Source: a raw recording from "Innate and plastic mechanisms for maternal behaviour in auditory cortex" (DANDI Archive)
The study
The authors image calcium in excitatory or inhibitory neurons of the auditory cortex of female mice while playing pure tones, recorded pup distress calls, or calls morphed to be faster or slower. They ask how much cortical sensitivity to pup calls is innate, and how experience with pups and oxytocin shape it.

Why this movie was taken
It is one of many recordings, made to compare the same kind of imaging before and after co-housing with a mother and litter. Mouse NV36 (C57BL/6) is a pup-naive virgin female at baseline. Prototypical pup calls, those with the most common interval between syllables, were played (the session name lists 71b, j6a and 61f); sound times are not stored. One grey panel shows in vivo two-photon imaging of a calcium indicator (type not recorded) in excitatory neurons; a cell brightens as calcium rises with firing. Imaging ran at 3.9 frames/s; this 59 s excerpt uses raw frames 950-1183 of 1220. Scale is not recorded. A running mean of 3 frames (0.8 s) and slight smoothing blur fast changes. Contrast is fixed; motion and bleaching are uncorrected, so tissue movement or focus change can also alter brightness. The excerpt was not chosen for its content and may be uneventful.

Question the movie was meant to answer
Do excitatory neurons in a naive female's auditory cortex change activity while prototypical pup calls are played, and which ones?

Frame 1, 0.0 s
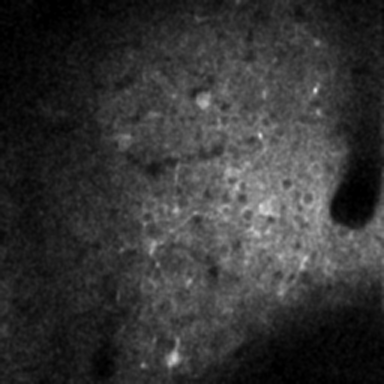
Excitatory neurons of the auditory cortex sit here in a dense mesh of their own dendrites and axons, the neuropil, which supplies most of the diffuse signal. When such a neuron fires, voltage-gated channels admit calcium, the indicator binds it and the soma brightens within a fraction of a second, then fades over roughly a second as calcium is pumped out and released from the indicator. Sound reaches these cells through the thalamus, while local inhibition normally keeps responses brief and sparse. The recording asks which cells respond to prototypical pup calls in a female who has never lived with pups, and so how much sensitivity exists before experience.

At this moment most somata near the large, blunt-ended dark gap appear as faint rings around dark centres, as expected when the indicator fills cytoplasm but stays out of the nucleus; some dark spots may be unlabelled cells or small vessels. The gap itself is probably a blood vessel or its shadow. A few cells are bright throughout, including one with a process rising from it, and thin dendrites are visible. One frame cannot separate firing from high expression or indicator-filled nuclei, so this serves as the baseline, with no response yet identifiable.

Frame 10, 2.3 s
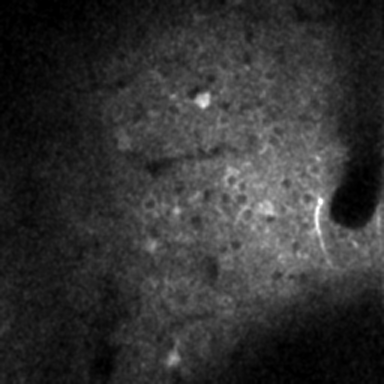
A dendrite-like process beside the large vessel has probably taken in a large calcium load: it is absent at first, faint near 2.0 s and by 2.3 s brighter than any soma, along a long, curved stretch. Calcium entering through voltage-gated channels and NMDA receptors, driven by local synaptic input or by spikes travelling back from an out-of-plane soma, could do this.

Earlier, the neuron left of centre brightened with its branching dendrites around 0.5 s. The dendrites were lost by about 1.3 s while the soma faded more slowly, as expected after a short burst of spikes. A short process below the vessel's blunt end and a flat segment near the lower dark border then flashed together, peaking at 1.5 s and mostly gone by 2.3 s. The round, filled cell near the top rose by about a third, peaking near 1.8 s, while most ring-shaped somata hardly changed, fitting sparse activity.

Nuclear shadows and vessels stay in place throughout, so refocusing could matter only for the thinnest processes. Without sound times, none of these changes can be assigned to a pup call.

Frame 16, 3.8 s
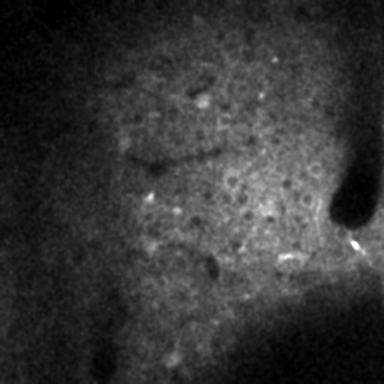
Calcium is clearing from the dendrite-like process beside the large vessel while other small compartments load up. That process holds its peak to about 2.8 s, then fades to a faint trace by 3.8 s, as expected when pumps and exchangers remove calcium after input stops. This supports the earlier reading of a transient.

From about 3.3 s, the short process just below the vessel's blunt end brightens strongly, together with the flat segment near the lower dark border. Both had flashed at 1.5 s, so this is a second, larger load in the same pair, which are probably branches of one neuron or share an input. A compact spot at the edge of a ring-shaped soma left of centre peaks earlier, at 3.6 s, so it probably belongs to a different cell. The round cell near the top dims to 3.6 s, while most ring-shaped somata stay quiet.

A faint curved line, probably a small vessel, is a little clearer from about 3 s, so slight movement in depth is possible. The nuclear shadows around it stay sharp, and a large change of plane is unlikely.

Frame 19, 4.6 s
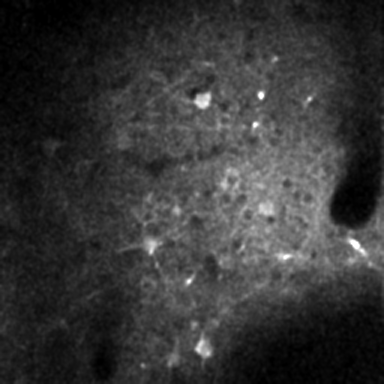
Several neurons have probably raised their calcium within half a second, the first coordinated episode of the excerpt. A soma near the lower dark border, barely visible at 3.8 s, brightens steeply to 4.6 s with a process rising from it. The neuron left of centre loads its soma and thin dendrites over the same interval, two compact spots beyond the round cell flare, and the process and flat segment below the large vessel hold high calcium. The round cell itself brightens by about half.

The diffuse neuropil signal rises with them, to about 15% above its usual level by 4.4 s. In other cortex, neuropil calcium reflects many axons and dendrites together (PMC5519560), so a shared input to this patch could explain both, whether sound-driven or part of a spontaneous fluctuation.

The plane has not clearly changed: nuclear shadows and both vessels stay where they were, although the curved vessel-like line is less distinct. Small movements in depth alter a soma's brightness little but can affect micrometre-sized processes (PMC7318612), so only the finest branches are in doubt. Without sound times, this episode cannot be called a pup-call response.

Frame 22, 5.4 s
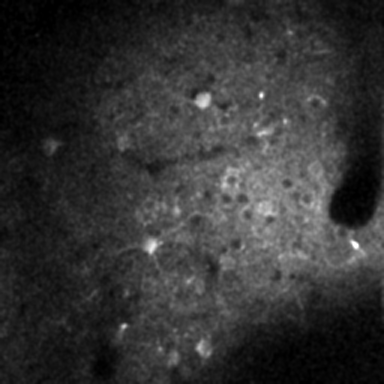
The left-of-centre neuron is still accumulating calcium in its soma while its dendrites begin to clear. The soma climbs to its highest level at 5.4 s as its lower dendrite fades, though another branch, running toward the large vessel, becomes traceable by 5.1 s. Repeated spikes would keep the soma loaded, and different branches can clear at different rates.

The other members of the 4.6 s episode are already declining: the soma near the lower border, the spots beyond the round cell, the flat segment and the compact process below the left-of-centre neuron all dim, each at its own pace, and the neuropil falls too. This fits calcium clearance in separate cells after a shared rise.

Meanwhile a new process lights up beside the upper large vessel. A flat segment near the end of the small vessel, a spot and a streak that bends around a dark, nucleus-sized shadow brighten together between 4.9 and 5.4 s. A short process near the lower dark gap joins by 5.1 s. The round cell dims, and no pup call can be linked.

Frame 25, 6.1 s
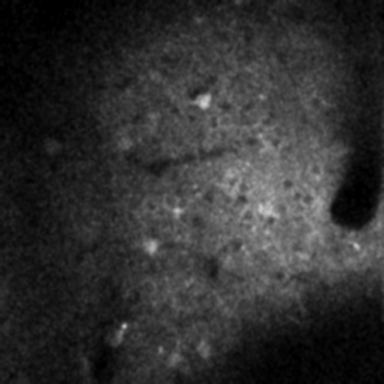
The neurons of the last episode are clearing their calcium, at rates that differ between cells and compartments. Between 5.4 and 6.1 s the left-of-centre neuron loses its traceable dendrites and its soma falls by more than a third. The soma near the lower dark border declines more slowly and remains as a faint body. The process below the large vessel and the spots beyond the round cell fade too, and the new arc beside the upper vessel dims within 0.7 s. Pumps, exchangers and release from the indicator would do this, faster in thin processes than in cell bodies.

The neuropil drops to a low at about 6.1 s, so the whole patch quietens as the cells do. Lower background makes faint rims and the small vessel look different without any need for movement. The short process near the lower dark gap is an exception, staying bright to about 5.9 s before it fades, which argues against a single change of focus dimming everything. The round cell returns toward its earlier level, and no pup call can be linked.

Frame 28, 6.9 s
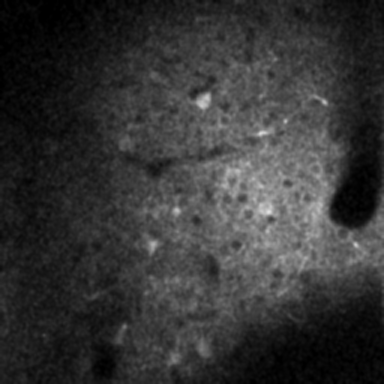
A single dendrite or axon beside the upper large vessel is probably loading with calcium again. Its streak near the vessel, the flat segment near the end of the small vessel and the compact spot between them, which lit together at 5.4 s and dimmed by 6.1 s, all rise again from about 6.4 s. The three lie along one gentle arc, as expected of a process weaving through a thin optical section. Their shared rise and fall fit spikes or strong local input reaching one process better than separate chance events.

The neuropil recovers from its low at the same time, so the process may be taking part in a wider rise in local input. The small vessel and the nuclear shadows keep their places, and the central ring-shaped somata hardly change.

The left-of-centre soma keeps fading as its calcium clears. The soma near the lower border stays faint, and the round cell changes little. No pup-call response is identifiable.

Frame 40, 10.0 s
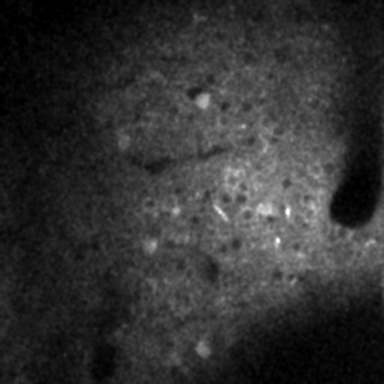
Calcium has probably risen almost together in three short dendrite segments among the central somata. Between 9.5 and 10.0 s an oblique segment, a short upright one and a compact spot all brighten sharply, while the neighbouring ring-shaped somata and the small vessel keep nearly the same outlines, and the oblique segment was already faintly in view. The segments could be branches of one neuron whose soma lies out of plane, invaded by back-propagating spikes, or separate dendrites sharing input.

The arc beside the upper vessel brightens to about 7.7 s, then its pieces fade together and are nearly gone by 9.0 s, as expected of one calcium transient along a single process. The neuropil peaks with its rise, about 10% above its usual level at 7.2 s.

The soma near the lower dark border has probably fired again: it brightens from about 6.7 s to 8.7 s and then fades over a couple of seconds. A spot beyond the round cell peaks near 9.0 s. Most somata, including the round cell, stay steady, with no identifiable link to a call.

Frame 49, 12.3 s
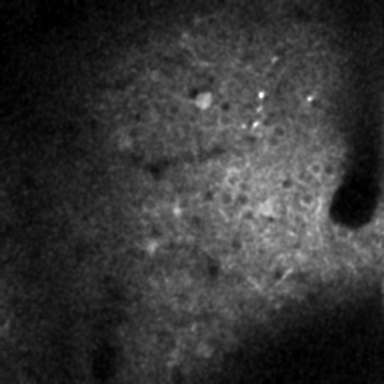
Two different sets of dendrites dominate this interval, with a quieter second between them. The three central segments stay bright to 10.2 s, fade together by 10.8 s and are essentially gone by 11.3 s. Calcium clearance from one neuron's branches, or from branches sharing input, would do this. The soma near the lower border keeps dimming slowly over the same period, as its own calcium clears.

Between 11.8 and 12.3 s, a chain of intense spots appears beyond the round cell near the top, with two oblique processes near the lower dark border. Two spots in the chain are the ones that flared at 4.6 s, so the same dendrite or axon, threading in and out of the plane, is probably loading again. The chain now outshines nearby somata. The neuropil climbs with it from a low at about 11 s, which fits a shared input arriving across the patch.

The round cell begins to brighten at 12.3 s, and the left-of-centre soma is slightly brighter too. The nuclear shadows and vessels stay in place. Most ring-shaped somata show no clear transient, so a somatic pup-call response remains unidentified.

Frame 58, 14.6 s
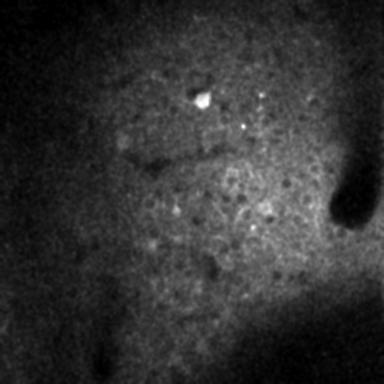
A dendrite-like process beside the blunt end of the large vessel has probably fired off another large calcium transient. Only a faint trace at 12.3 s, it outshines every soma along its length by 12.8 s, holds to about 13.3 s, then fades to near-background by 14.6 s. It lies exactly where a process lit up at 2.3 s, so the same dendrite has probably been driven twice.

The chain beyond the round cell peaks over the same half-second, and the arc beside the upper vessel lights up again, as does an oblique process below the small vessel. The neuropil is about 9% above its usual level at 12.5 s. Together these make a second coordinated episode, best explained by input shared across several neurons. Most then fade, but one chain spot outlasts the rest, so the chain may not be a single process.

The round cell rises in two steps, to a first peak at 13.1–13.6 s and a second at 14.6 s, suggesting repeated firing. Most ring-shaped somata stay quiet, and no link to a call can be made.

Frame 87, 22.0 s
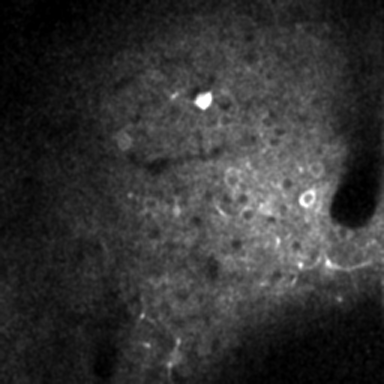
A ring-shaped soma beside the large vessel has very probably fired a burst. Its faint ring is already in the plane at 15.9 and 20.7 s, then nearly doubles in brightness between 21.2 and 22.0 s around a still-dark nucleus, while neighbouring rings barely change, so refocusing alone is unlikely. A swollen compartment with a process below that vessel, a branched set beyond the lower somata and the central oblique segment light up in the same second. Shared input could recruit them together.

Earlier, two other cells fired within a second of each other. The swollen compartment below the large vessel, with its curved process, flashes to a peak at 16.6 s and clears over the next two seconds. The round cell near the top dims to 15.4 s, then jumps by 16.9 s to the top of the display range and stays there to about 19.5 s, with a curved process that peaks at 17.4 s and is lost by 19.5 s. This is the round cell's strongest rise so far, and probably a sustained burst; thin dendrites can clear calcium faster than somata.

A quiet spell at 19.5–20.7 s separates the episodes. Either could be sound-evoked or spontaneous; without sound times, neither can be tied to a pup call.

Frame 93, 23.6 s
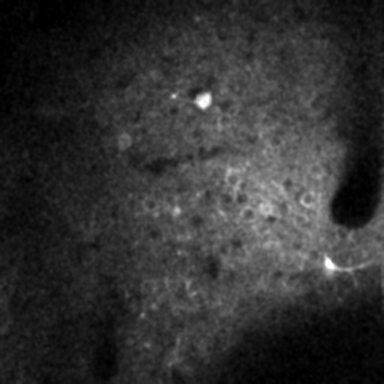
The ring-shaped soma beside the large vessel is clearing its calcium, which strengthens the reading of a brief burst. Its rim loses about a third of its added brightness by 22.3 s and half by 22.5 s, then declines more slowly to a faint ring by 23.6 s. It is still there around its dark nucleus, so the cell has probably stopped firing rather than left the plane. Pumps, exchangers and release from the indicator would set this decline.

The smaller compartments follow their own courses. The branched set beyond the lower somata peaks near 22.3 s and largely fades by 23.0 s, while the oblique segment among the central somata holds to about 22.5 s before dimming. A spot on the round cell's process also peaks at 22.5 s, outlasting the soma's own small rise, so calcium there may reflect local input. The swollen compartment below the vessel peaks at 22.5 s, dips by 23.3 s and then intensifies by 23.6 s, suggesting renewed calcium entry. These separate courses argue against a single shift of focus. The round cell dims slightly. No link to a call can be made.

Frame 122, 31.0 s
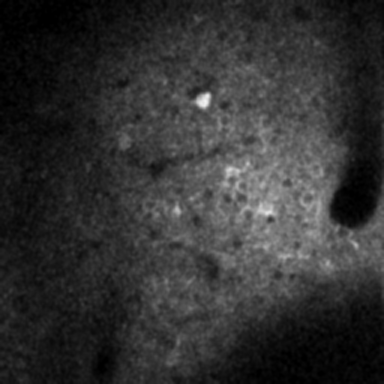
The ring-shaped soma beside the large vessel has very probably fired again. It is almost back to its faint ring at 24.6 s, then brightens to a second peak at 25.3 s, about two-thirds of the first, and clears by about 26.5 s around a dark nucleus. The round cell near the top jumps in the same moment, from its low at 25.1 s to a bright, full soma with a thin process by 25.6 s, so the two may share an input.

The swollen compartment below the large vessel, probably a small soma with its dendrite, holds very high calcium to about 26 s and then clears it, down to a faint spot by 29.7 s. Such persistence suggests repeated firing or sustained input rather than one brief burst.

A later episode follows at 27.9–28.7 s. The round cell peaks again, the arc beside the upper vessel lights up once more, and two compact spots left of centre flare together with a small ring-like body at the dark end of the small vessel. Shared input across these cells is possible. Most are gone by 29.7 s. By 31.0 s the short process under the blunt end and the flat segment return faintly together; this is too weak to separate a small calcium rise from slight movement in depth. No link to a call can be made.

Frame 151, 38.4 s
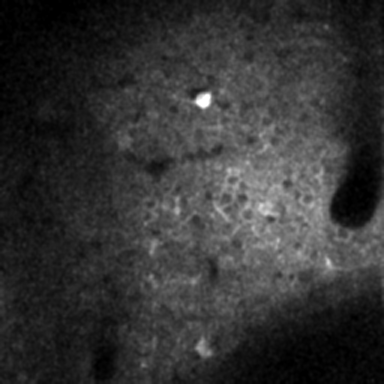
Calcium has very probably risen in the oblique segment and the compact, now elongated spot among the central somata, two of the three segments seen at 10.0 s. After a quiet spell to 33.5 s, both are bright by 34.8 s, stay high for about two seconds and fade by 38.4 s, leaving the oblique segment as a faint, thin line. A branched process near the lower dark border follows the same course. So close a match is typical of branches of one neuron; in other cortex, sibling dendrites correlate almost as tightly (PMC6974354). The short upright segment does not return, so it may belong to another cell.

Just before, at 34.1–34.6 s, a different group fires: a small soma far left, near the edge of the labelled tissue, nearly triples in brightness and shows a thin process, a ring-shaped soma left of centre brightens, and the compact spot beside its neighbour flares as it did at 3.6 s.

The round cell dims to 35.6 s, then brightens abruptly at 37.1 s with a thin process and stays bright, probably a renewed burst. The soma near the lower border rises from about 37.6 s to 38.4 s, as expected of firing there too. Most ring-shaped somata stay quiet, and no call can be linked.

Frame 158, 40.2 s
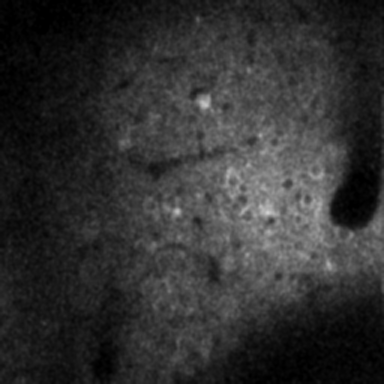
Several neurons are clearing calcium, and no new somatic burst is seen. The soma near the lower border falls from its peak at 38.4 s to about a third of it by 39.9 s, the course of a brief calcium transient, and the remaining trace of the oblique segment goes too. The round cell dims progressively, losing nearly half its brightness by 40.2 s along with its thin process, as expected when pumps and exchangers empty a soma after the burst proposed from 37.1 s. As the cell fades, its outline looks smaller and more patchy because less of it stands out from the neuropil.

The left-of-centre soma brightens slightly around 39.2 s, a weak rise that may reflect a few spikes.

The small vessel, with its side branch, and the curved vessel-like line are clear in this quiet period. Calcium does not shape vessels, so the tissue may have moved slightly in depth, but the nuclear shadows of the central somata keep their positions and contrast, so most cells are still cut at nearly the same level. Nothing here suggests a pup-call response.

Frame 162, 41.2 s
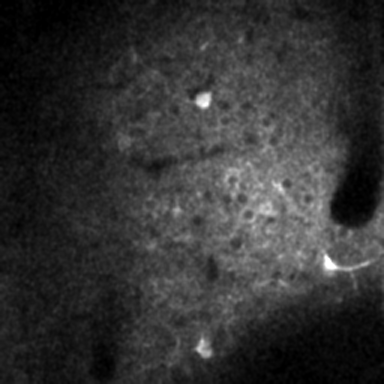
The swollen compartment below the large vessel has probably loaded with calcium again. It is a faint spot at 40.2–40.5 s, then brightens steeply from 40.7 s together with its curved process and a fine branch. By 41.2 s it outshines every other cell. Its tapered body, continuous with the process, favours a small soma with a dendrite over a branch point. Spikes spreading into the dendrite would raise calcium in both parts together, as seen.

The soma near the lower dark border rises from almost nothing over the same frames, to about four times its signal above background by 41.2 s. The round cell brightens by nearly half between 40.2 and 41.2 s, and a short streak among the central somata appears. These cells lie far apart, so their common onset suggests a shared input or a brief change in cortical state rather than direct coupling.

The curved vessel-like line is fainter than a second earlier, so a small movement in depth cannot be excluded. Nuclear shadows and the small vessel otherwise stay in place, which fits firing better than a new plane. Most ring-shaped somata stay quiet and no call can be linked.

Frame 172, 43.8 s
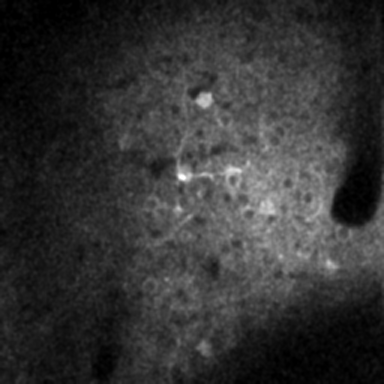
A neuron beside the small vessel has probably fired, filling its compact soma and several dendrites with calcium. Almost nothing of it is traceable at 43.0 s. By 43.8 s one process arches toward the round cell and a brighter, beaded one reaches the central ring-shaped soma, whose upper rim also brightens, though overlap does not show a synapse. Spikes invading the arbor would light soma and branches together, as seen. The soma and its process lie against the small vessel and brighten its edge, which accounts for part of that vessel's changed outline. An oblique process farther down appears too, perhaps from another cell.

The swollen compartment below the large vessel declines throughout: still intense at 42.0 s, it dims with its process to a small patch by 43.8 s. This gradual course favours calcium clearance and strengthens the loading reading at 41.2 s. The soma near the lower border also clears, losing about half its signal by 43.0 s, faster than the swollen compartment. Two cells that rose together thus recover at different rates, which a return of focus would not produce. Most rings stay quiet, and no call can be linked.

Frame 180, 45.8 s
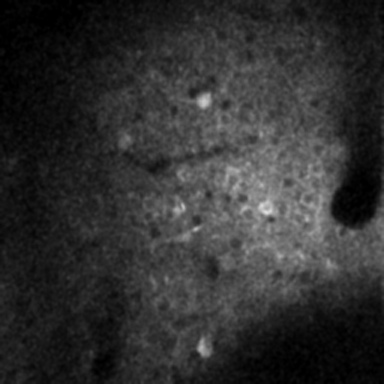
The neuron beside the small vessel is clearing its calcium, dendrites first. Its arching process and most of the beaded one fade between 44.0 and 44.5 s, while the soma declines more slowly, still at about half its peak at 45.1 s and a faint ring by 45.6–45.8 s. Thin dendrites have more membrane for their volume, so pumps can empty them faster than the soma; slower somatic kinetics are also reported in other cortical pyramidal cells (PMC6974354). The remaining ring suggests the cell stayed at least partly in the plane, which strengthens the burst reading at 43.8 s. The bright upper rim of the central ring-shaped soma fades with the dendrites, so it was probably the process crossing that cell rather than the cell's own firing.

The soma near the lower border brightens again from about 44.5 s to a peak at 45.8 s, probably its own renewed firing. The patchy central soma opens into a ring, and the lower oblique process is replaced by one at a shallower angle with a bright tip; slight movement in depth could contribute to these. The round cell is nearly steady, and no call can be linked.

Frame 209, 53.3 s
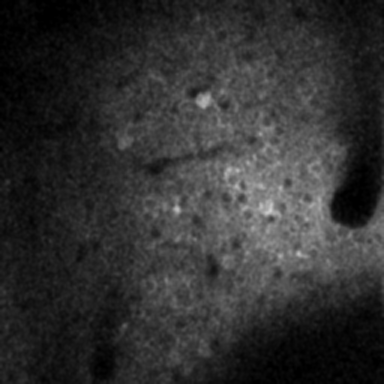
Small dendritic compartments have probably taken in calcium in two brief, separate episodes, while most somata stayed quiet. At 48.1–48.4 s two compact spots among the left-of-centre rings outshine every cell, with a small ring-like body at the dark end of the small vessel. The same trio lit up at 28.4 s, so it is probably one neuron, perhaps with that body as its soma, driven a second time. By 49.7 s only a faint oblique streak remains at the brighter spot's position, as expected of a process that stayed in the plane and was clearing calcium.

From 48.9 s a different, scattered set appears in the lower field, peaking at about 49.2 s and including a compact spot, a beaded oblique process and a short curved one. Nearly all are lost by 50.7 s. They could share input or belong to one arbor. The neuron beside the small vessel brightens weakly near 49.7 s, and the rim it crosses brightens with it.

The soma near the lower border falls to less than half its peak by 48.4 s, then lingers as a faint body until 52.0 s, fitting slow calcium clearance with perhaps a little further firing. The round cell dims only slightly, and no call can be linked.

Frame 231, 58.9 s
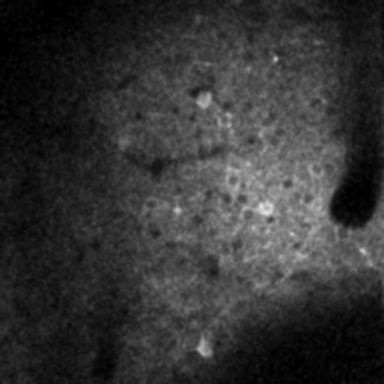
A single dendrite or axon beside the upper large vessel has probably fired a brief calcium transient, repeating the arc seen at 5.4, 7.7, 13.3 and 27.9 s. After a quiet spell, its flat segment near the end of the small vessel is faint at 56.1 s. By 56.8 s that segment, the streak near the large vessel and a spot between them are bright together. By 57.9 s only weak remnants persist in place while the central rings and small vessel stay recognisable. Calcium clearance explains this better than refocusing, and the same pieces have risen together each time, so they very probably belong to one process.

At 58.9 s the soma near the lower border brightens steeply with its process, as a thin process below the large vessel and a ring above the small vessel emerge. The patchy central cell and the neuropil brighten too. Input shared across the patch would do this; the nuclear shadows and vessels keep their places, so a depth shift is a weaker explanation.

The round cell is nearly steady. Activity across the excerpt stays sparse and often dendritic; without sound times, no pup-call-responsive neuron can be named.

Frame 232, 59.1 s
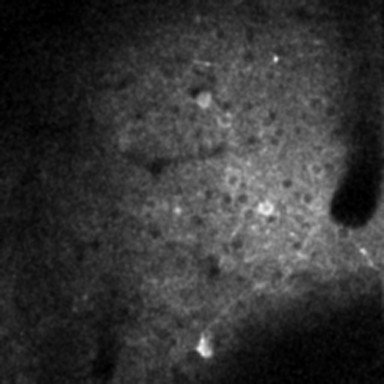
The neuron near the lower dark border is probably still gaining calcium, because its soma brightens further as a long, thin dendrite becomes traceable from its tapered tip toward the central somata. Spikes travelling back from the soma would raise calcium in both parts together. This is the same cell that loaded at 4.6, 8.7, 38.4, 41.2 and 45.8 s, and its present level is the highest of all.

The neuropil is about 10% above its usual level, so this looks like the start of another coordinated episode. The patchy central cell has opened into a bright ring around a dark nucleus and is brighter than at any earlier time, though by only about a sixth over its usual level, so part of this is the rise around it. A short oblique process appears nearby, while the round cell hardly changes.

Slight movement in depth could sharpen the central rim, but the nuclear shadows and vessels remain in place and would not explain the new soma signal. The recording ends before any decay can be seen, and no pup call can be linked.

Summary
Excitatory neurons in auditory cortex receive sound-driven input through the thalamus and fire under local inhibition. Spikes and synaptic input admit calcium, which brightens the indicator until pumps and exchangers clear it. Over 59 s, activity in this naive female was sparse, repeated and often confined to dendrite-like processes.

The ring-shaped cell beside the large vessel fired twice: it nearly doubled in brightness by 22.0 s around a dark nucleus, faded, and peaked again at 25.3 s. The round cell near the top jumped at 16.9, 25.3 and 37.1 s and was at the top of the display range from 16.9 to about 19.5 s. A small soma-like compartment below the large vessel loaded at 16.6, 22–26 and 41.2 s. The soma near the lower border rose at 4.6, 8.7, 38.4, 41.2, 45.8 and 58.9–59.1 s, usually clearing over one to three seconds. A neuron beside the small vessel probably fired near 43.8 s.

Some changes clustered, notably at 4–5, 12.5–13.5 and 59 s, when diffuse neuropil signal also rose by 9–15%. Nuclear shadows and vessels stayed in place throughout, with sideways drift far smaller than a soma. Slight movement in depth remains possible for thin processes, but it does not explain the main events.

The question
The movie answers this only partly. Some excitatory neurons very probably changed activity during the session: the ring-shaped cell beside the large vessel (22.0 and 25.3 s), the round cell (16.9, 25.3 and 37.1 s), the compartment below the large vessel (16.6, 22–26 and 41.2 s) and the soma near the lower border are the strongest cases. The neuron beside the small vessel (43.8–45.8 s) and a small soma far left (34.6 s) are probable. Most ring-shaped somata stayed quiet.

Whether calls caused any change cannot be answered. Sound times are missing, the excerpt includes no identifiable silent period or control sound, and the neuropil rises show no clear regular rhythm that could stand in for call times. Spontaneous firing fits equally well. Quiet somata do not show insensitivity either, since 0.8 s averaging can hide brief, weak responses.

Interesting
1. The same thin segments activate repeatedly as sets: the arc beside the upper vessel at 5.4, 7.7, 13.3, 27.9 and 56.8 s, a central pair at 10.0, 22.3 and 35–36 s, and two spots left of centre at 28.4 and 48.4 s. Members of each set rise and fall nearly together (correlations 0.84–0.93, against about zero between unrelated segments), as sibling branches do in other cortex (PMC6974354). Confidence is high for repeated calcium rises, moderate that each set is one neuron, low for back-propagating spikes versus local input. Fast volumetric imaging with a calcium-independent second label would trace each arbor.

2. Neuropil rises accompanied some clusters of active cells. This could reflect sound-driven input or a spontaneous change in cortical state. Confidence is moderate for the coincidence, low for its cause. Stored sound times and a record of the animal's movement would separate these.

3. The round cell lacks a dark nucleus and stays bright for long periods. It could be very active, or have indicator in its nucleus from high expression. Its filled appearance is clear; its meaning is uncertain. Targeted electrical recording and later histology would separate these.

4. In the neuron beside the small vessel, dendrites faded before the soma (44.0–45.6 s). This could reflect faster clearance in thin processes. Confidence is moderate. Faster imaging during evoked spikes would test it.

